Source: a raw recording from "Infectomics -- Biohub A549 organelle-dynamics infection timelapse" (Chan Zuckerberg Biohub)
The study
Live A549 human lung adenocarcinoma cells carrying fluorescent reporters are imaged in 3D over time on Mantis, a combined label-free and light-sheet microscope. With this marker the archive holds 30 Zika virus fields (MOI 5, five wells) and 6 uninfected fields (one well).

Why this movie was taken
It is one field of that collection, made to record organelle dynamics during infection, and was not chosen for what it shows. Left panel: fluorescence, green = G3BP1 (cytosolic; gathers in stress granules), magenta = pAL17 (viral infection reporter). The record does not give its design; from general knowledge, such flavivirus sensors are anchored in the endoplasmic reticulum and move into the nucleus once cut by the viral protease. Right panel: label-free phase of the same field, one plane. 55 frames, 30 min apart, 3 to 30 h after infection (taking the archive's 'hours post perturbation' as the first frame); 0.227 µm per pixel. Fluorescence is a projection that may not span the cells' whole depth, reduced in size, with gamma 0.7 and fixed contrast; the brightest parts can saturate. Bleaching, drift and focus are uncorrected.

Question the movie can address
Do G3BP1 distribution, the infection reporter and cell shape change after virus is added, and if so when and in which cells?

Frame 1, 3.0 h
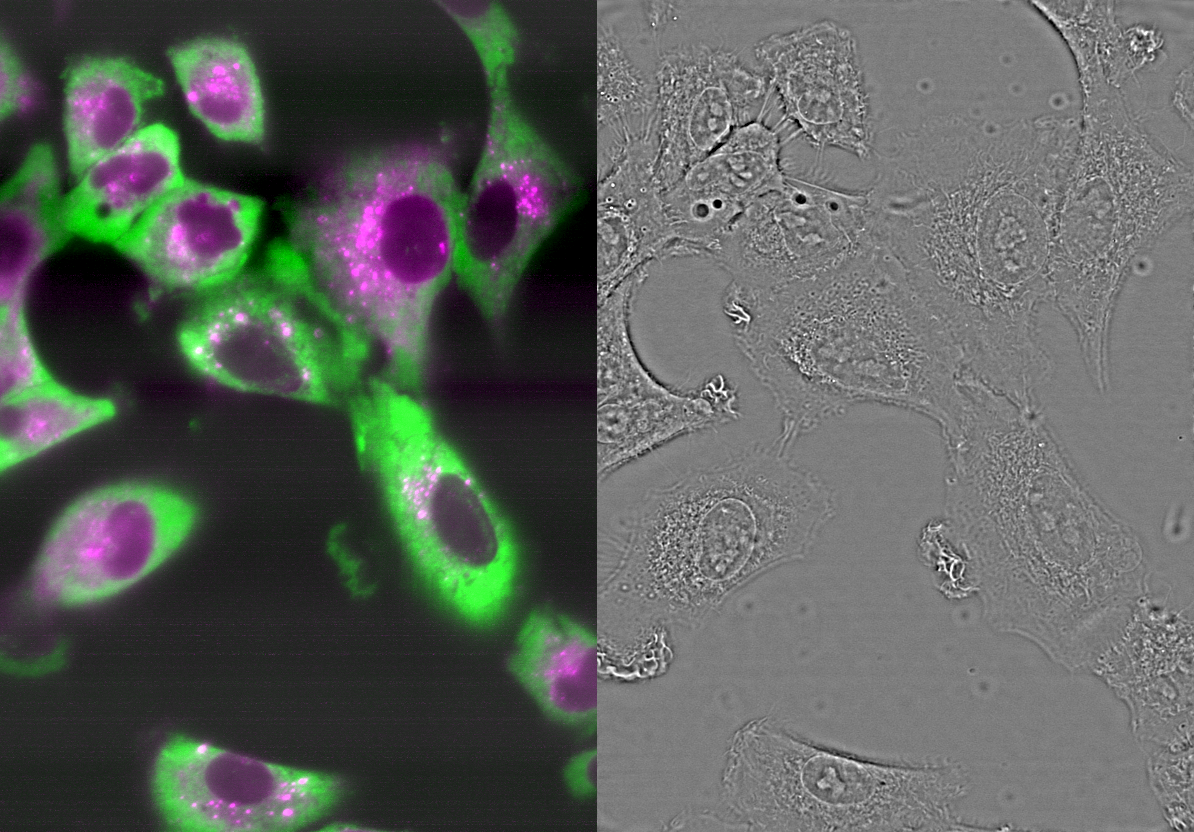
These A549 lung epithelial cells are set up to report two sides of a Zika infection: the host's stress response and the virus's protease. G3BP1 is an RNA-binding protein normally dispersed in the cytosol. When translation stalls and mRNA leaves the ribosomes, it condenses with that mRNA into stress granules, which flaviviruses are known from other work to suppress or subvert. Zika translates its genome on the endoplasmic reticulum and builds replication sites there. If pAL17 has the usual design, NS2B-NS3 protease made at that membrane would cut it and send its fluorophore into the nucleus.

At 3 h the cells look unstressed. G3BP1 fills the cytoplasm smoothly and is kept out of nuclei, with no clear granules, though its level varies from cell to cell. The reporter sits mostly beside the nucleus, in a haze with bright puncta, probably ER or Golgi clusters or lysosomes holding turned-over protein. Many nuclei already carry a weaker, variable reporter signal, as they do in uninfected fields at this time, so I take it as baseline leak or out-of-focus light; only a later rise within a cell would suggest cleavage. In phase, the cells are spread and attached, with intact nuclear outlines and nucleoli; one small cell's nucleus is scalloped, probably by vacuoles pressed against it, which is not evidence of infection.

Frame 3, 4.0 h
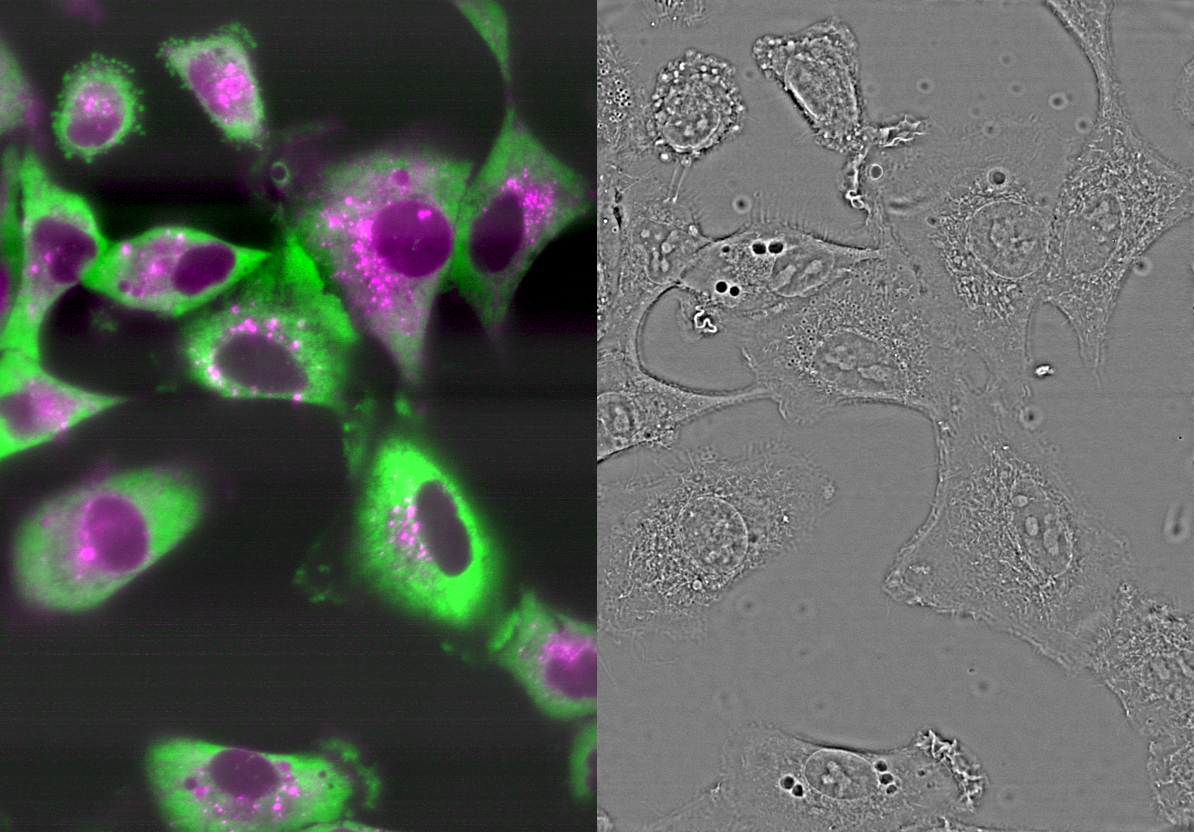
The cells are remodelling their surfaces, with no sign yet of a stress-granule response or viral protease activity. Ruffles containing G3BP1-bearing cytoplasm come and go at free edges within half an hour. The lowest cell gains vacuoles by 3.5 h and has them on both sides of its nucleus by 4 h. They look dark in phase and exclude G3BP1, so they are probably fluid-filled macropinosomes formed when ruffles fold back. The upper-group cell whose nucleus was scalloped at 3 h carries similar vacuoles; its nucleus is a smooth oval by 4 h, so vacuoles probably dented it only briefly.

In the upper group, cells part and one elongates. Its uppermost member rounds up and sprouts small blebs filled with G3BP1, and its neighbour shows fewer. Blebs form where actomyosin pressure lifts membrane off the cortex; lost adhesion, light stress or early death could cause this, so infection cannot be inferred. Elsewhere G3BP1 stays diffuse, and nuclear reporter shows no consistent rise.

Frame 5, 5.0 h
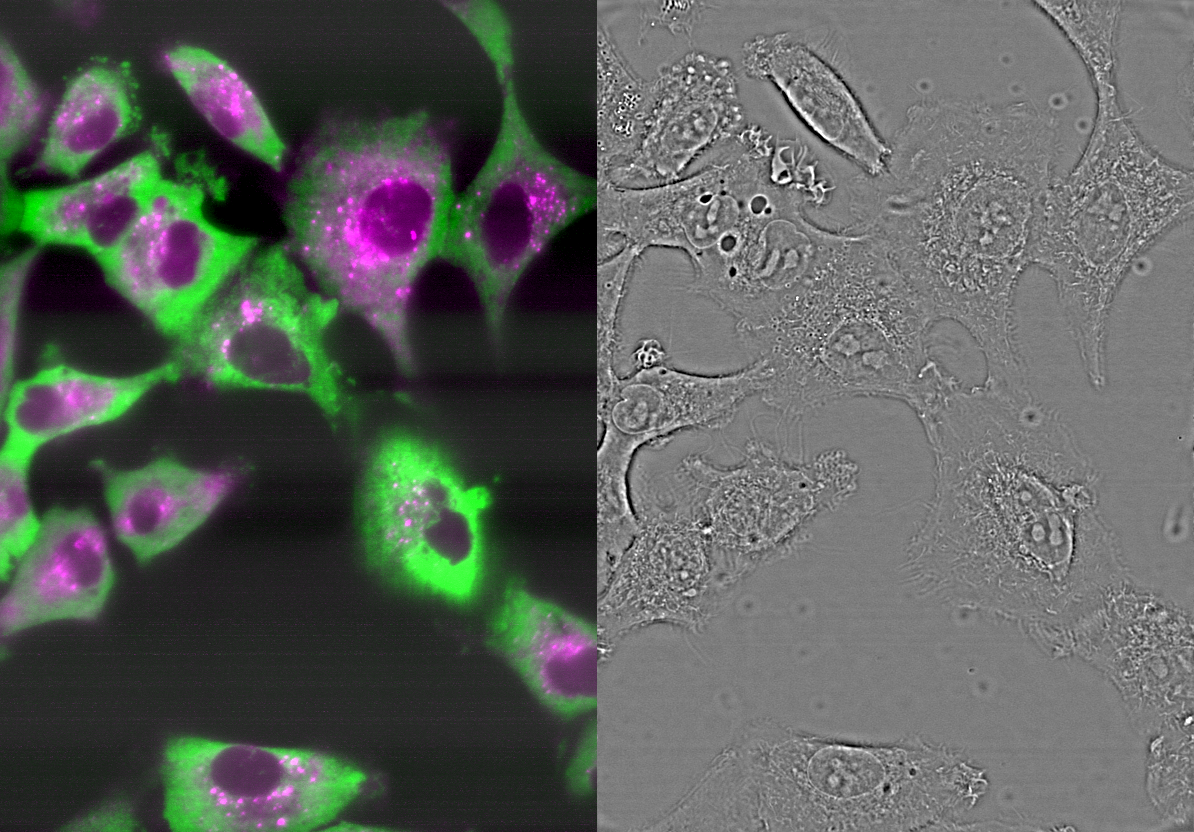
The large cell at the lower left has divided, so at least this cell kept cycling. Its round nucleus is lost by 4.5 h, when reporter mixes with cytoplasmic G3BP1 around a patch excluding both, probably condensed chromosomes. Fine fibres around it are probably retraction fibres keeping it attached. By 5 h two smaller cells are spreading apart with ruffled edges and G3BP1-poor nuclei. Reporter signal is visible over these new nuclei, but division mixes the compartments and some may be out of focus, so it does not show cleavage.

The blebbing cell smooths by 4.5 h, then spreads with blebs mainly along one side, which argues against early death and favours reversible cortical contraction. The lowest cell's vacuoles shrink almost to dots, while separate vacuoles in an upper cell give way to one large one and then several, consistent with macropinosomes fusing, resorbing and re-forming. G3BP1 shows no clear stress granules, and nuclear reporter does not rise consistently.

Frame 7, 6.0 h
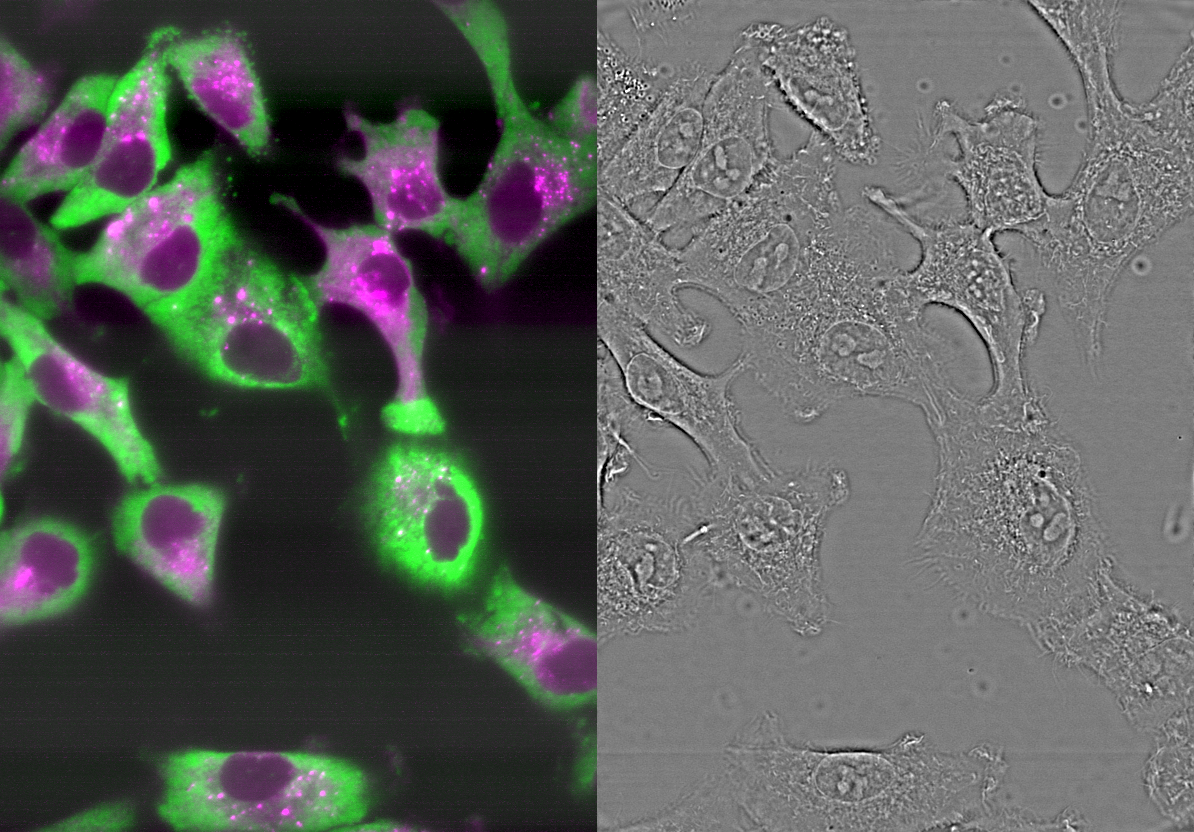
A second cell has divided, the large reporter-rich one in the upper right group, so proliferation continues 6 h after virus was added. By 5.5 h its round nucleus has given way to a narrow patch excluding reporter and G3BP1, probably the metaphase plate. The cell stays angular and tethered by long processes, so it rounds incompletely. By 6 h two daughters share the reporter puncta, suggesting the organelles were partitioned between them. One daughter keeps a long process that ends on a G3BP1-rich swelling. The swelling has the high G3BP1 and low reporter of the cell below, so it is probably that neighbour's ruffling edge, reached by the process, rather than part of the daughter.

The earlier daughters' nuclei have enlarged, with reporter gathered beside them, consistent with chromatin decondensing and nuclear import resuming as the ER and Golgi reorganize. The upper cell's vacuoles have disappeared, again reversible, while the spindle-shaped cell broadens and gains marginal blebs.

G3BP1 remains diffuse; small dots at cell edges look like blebs or membrane remnants, not stress granules. Nuclear reporter still shows no consistent rise across cells.

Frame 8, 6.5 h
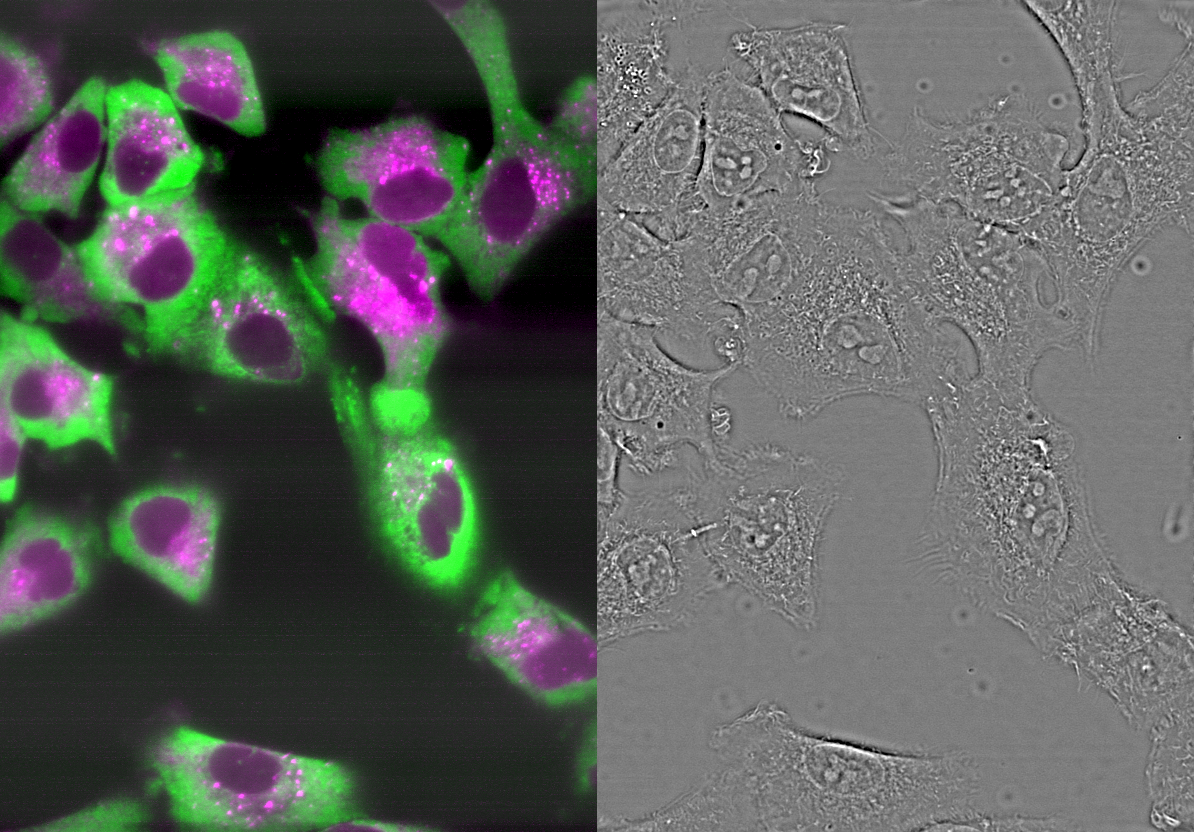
The newly divided upper-right pair is returning to interphase shape. Both daughters flatten and pull in their thin processes, and their nuclei enlarge, probably as chromatin decondenses and import resumes. Reporter caps one side of the upper nucleus and packs beside its sister's irregular one, consistent with perinuclear ER and Golgi reforming. Their nuclear signal is easier to see, but bright reporter lies around or over it and mitosis mixed the compartments, so cleavage is not shown. Between the lower-left daughters, a short refractile strand persists in phase, possibly a midbody bridge awaiting abscission.

The G3BP1-rich swelling at the daughter's lower tip compacts into a globule, still best read as the edge of the cell below. That cell's nucleus narrows and folds, probably deformed by traction or crowding. Its nuclear reporter has edged up since 5 h, but with the nucleus folded under bright cytoplasm this is not yet evidence of cleavage. The left spindle-shaped cell retracts its tail and broadens.

G3BP1 streaks lie along thin cell borders, suggesting folds or ruffles rather than stress granules.

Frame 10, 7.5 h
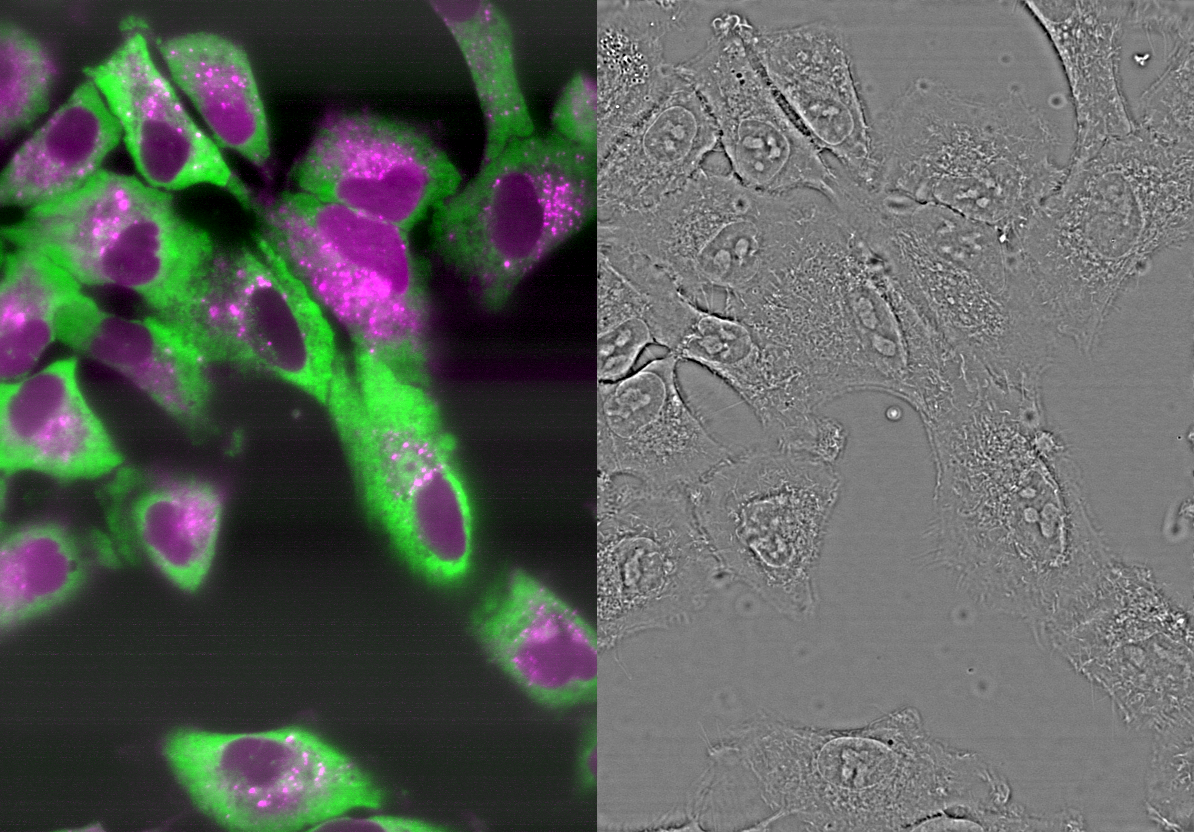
The first hint of viral cleavage appears while the cells are still adjusting contacts and shape and before any stress granules. In the G3BP1-rich cell below the upper-right daughters, nuclear reporter has nearly doubled since 5 h and now exceeds the surrounding cytoplasm. Its nuclear G3BP1 has not risen with it, so overlying cytoplasm is a poor explanation. Nuclei in uninfected fields stay dimmer than their cytoplasm. A faint G3BP1 ring also appears beside this cell's nucleus by 7 h.

The G3BP1-rich globule opens into a broad sheet continuous with this same cell, so it was this cell's edge. Its nucleus is still notched at 7 h but a smooth oval by 7.5 h, so its folding was reversible. Its upper-left neighbour's nucleus elongates along the shared border, probably as cytoskeletal tension realigns, and another nucleus in the left group becomes indented.

The G3BP1 streaks widen along the border, as expected if ruffles flattened. The upper-right daughters spread further and disperse their reporter puncta; their nuclear reporter creeps up, though recent mitosis complicates it. The strand between the lower-left daughters is gone by 7 h, consistent with abscission, though it may have left the phase plane.

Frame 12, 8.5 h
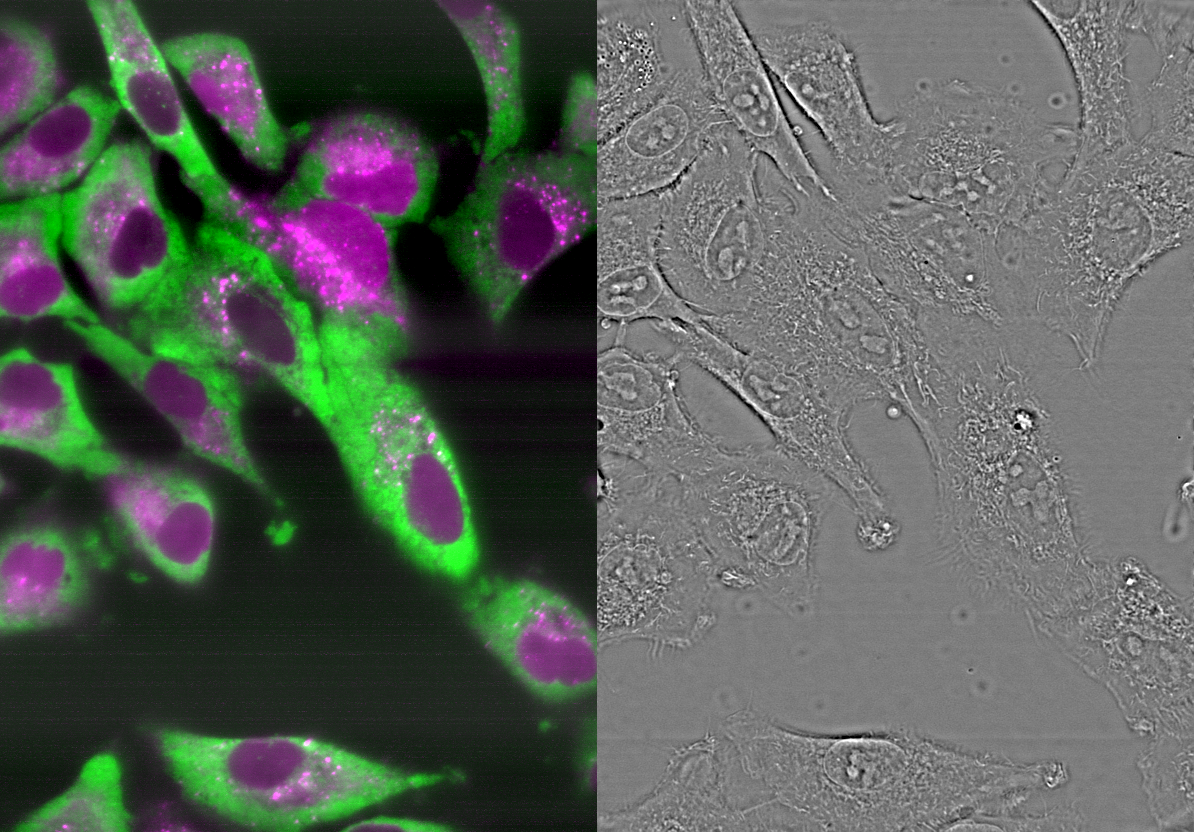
Reporter is now moving into the nucleus of the G3BP1-rich cell, while several cells polarise into migratory shapes and G3BP1 stays diffuse. That cell's nuclear reporter is over twice its 5 h level and over twice its own cytoplasm, a state absent from uninfected fields at this time. NS2B-NS3 cleavage is the likely cause; a reporter of this kind began to translocate about 8 h after dengue infection (PMC9640912). The lower upper-right daughter's nuclear reporter also climbs, with puncta gathered along one side of its nucleus; bright overlying cytoplasm makes it less certain.

The cell bordering the gap in the left group sends a tapering process into the free space. The detached-looking G3BP1 patch ahead of it advances at each time point, and phase shows it is the process's ruffled tip, so it is thick cytoplasm rather than a stress granule. The lowest cell also narrows to a ruffled tip, and the angular upper cell becomes a long spindle by 8.5 h. Rac-driven actin assembly at the front, with contraction behind, is the probable cause; A549 cells move this way without infection. A broad ruffle on a lower-left daughter flares at 8 h and is largely gone by 8.5 h. The indented left-group nucleus remains notched.

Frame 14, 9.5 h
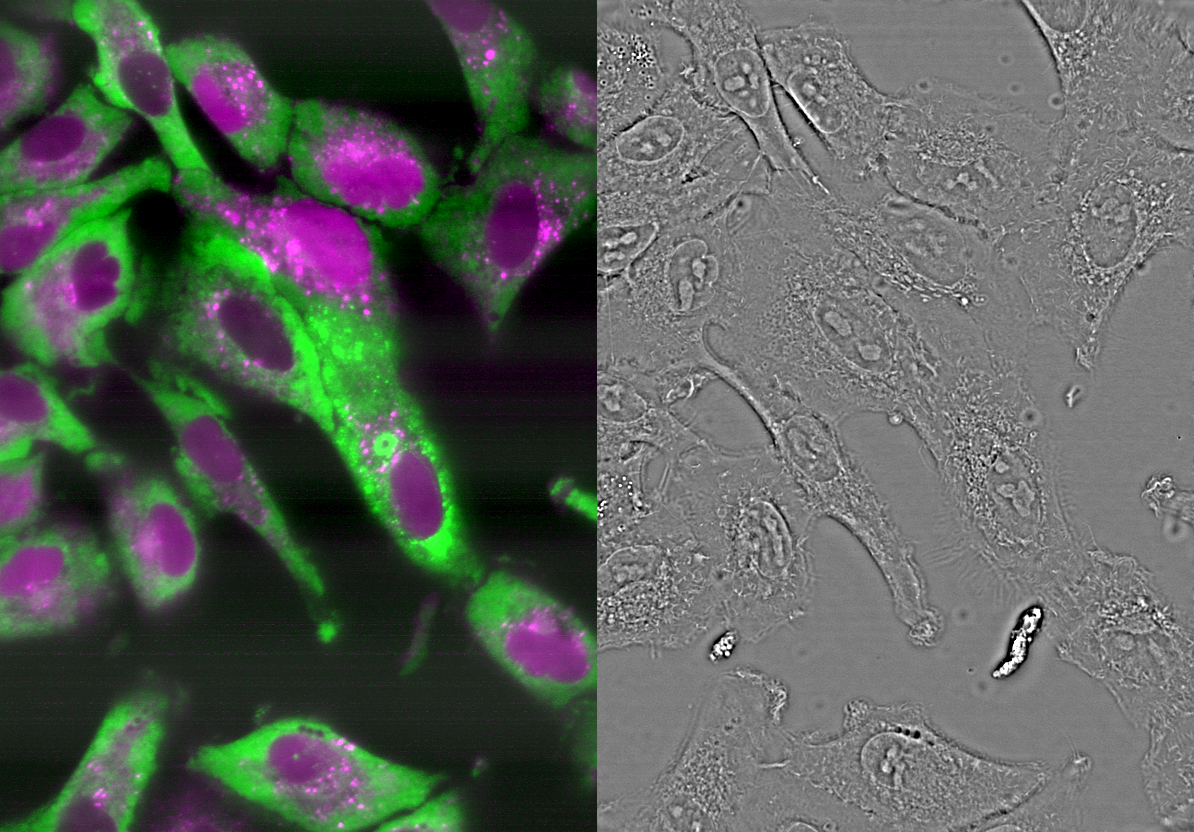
The first candidate stress-granule response appears in the long, G3BP1-rich cell below the upper-right daughters, after its nuclear reporter has already risen. Its cytoplasm is smooth at 8.5 h, finely granular by 9 h, and scattered with distinct G3BP1 puncta by 9.5 h. Growth over two time points suggests condensation of G3BP1 with mRNA released from stalled ribosomes. Its nuclear reporter has more than doubled since 5 h, so viral double-stranded RNA acting through PKR is a plausible trigger, with high G3BP1 favouring condensation. Uninfected fields under the same illumination show no such response, which makes light stress less likely. A G3BP1 ring, faint earlier, sharpens beside its nucleus among reporter puncta, perhaps surrounding a vacuole. Neighbouring cells remain largely diffuse.

The spindle-shaped cell in the left group advances its tip while its rear thins and pulls away from neighbours. The notched nucleus nearby becomes more lobed as its cell separates from the group, suggesting cytoskeletal deformation. The lowest cell withdraws its tapered end and forms vacuoles beneath a ruffled edge, consistent with renewed macropinocytosis.

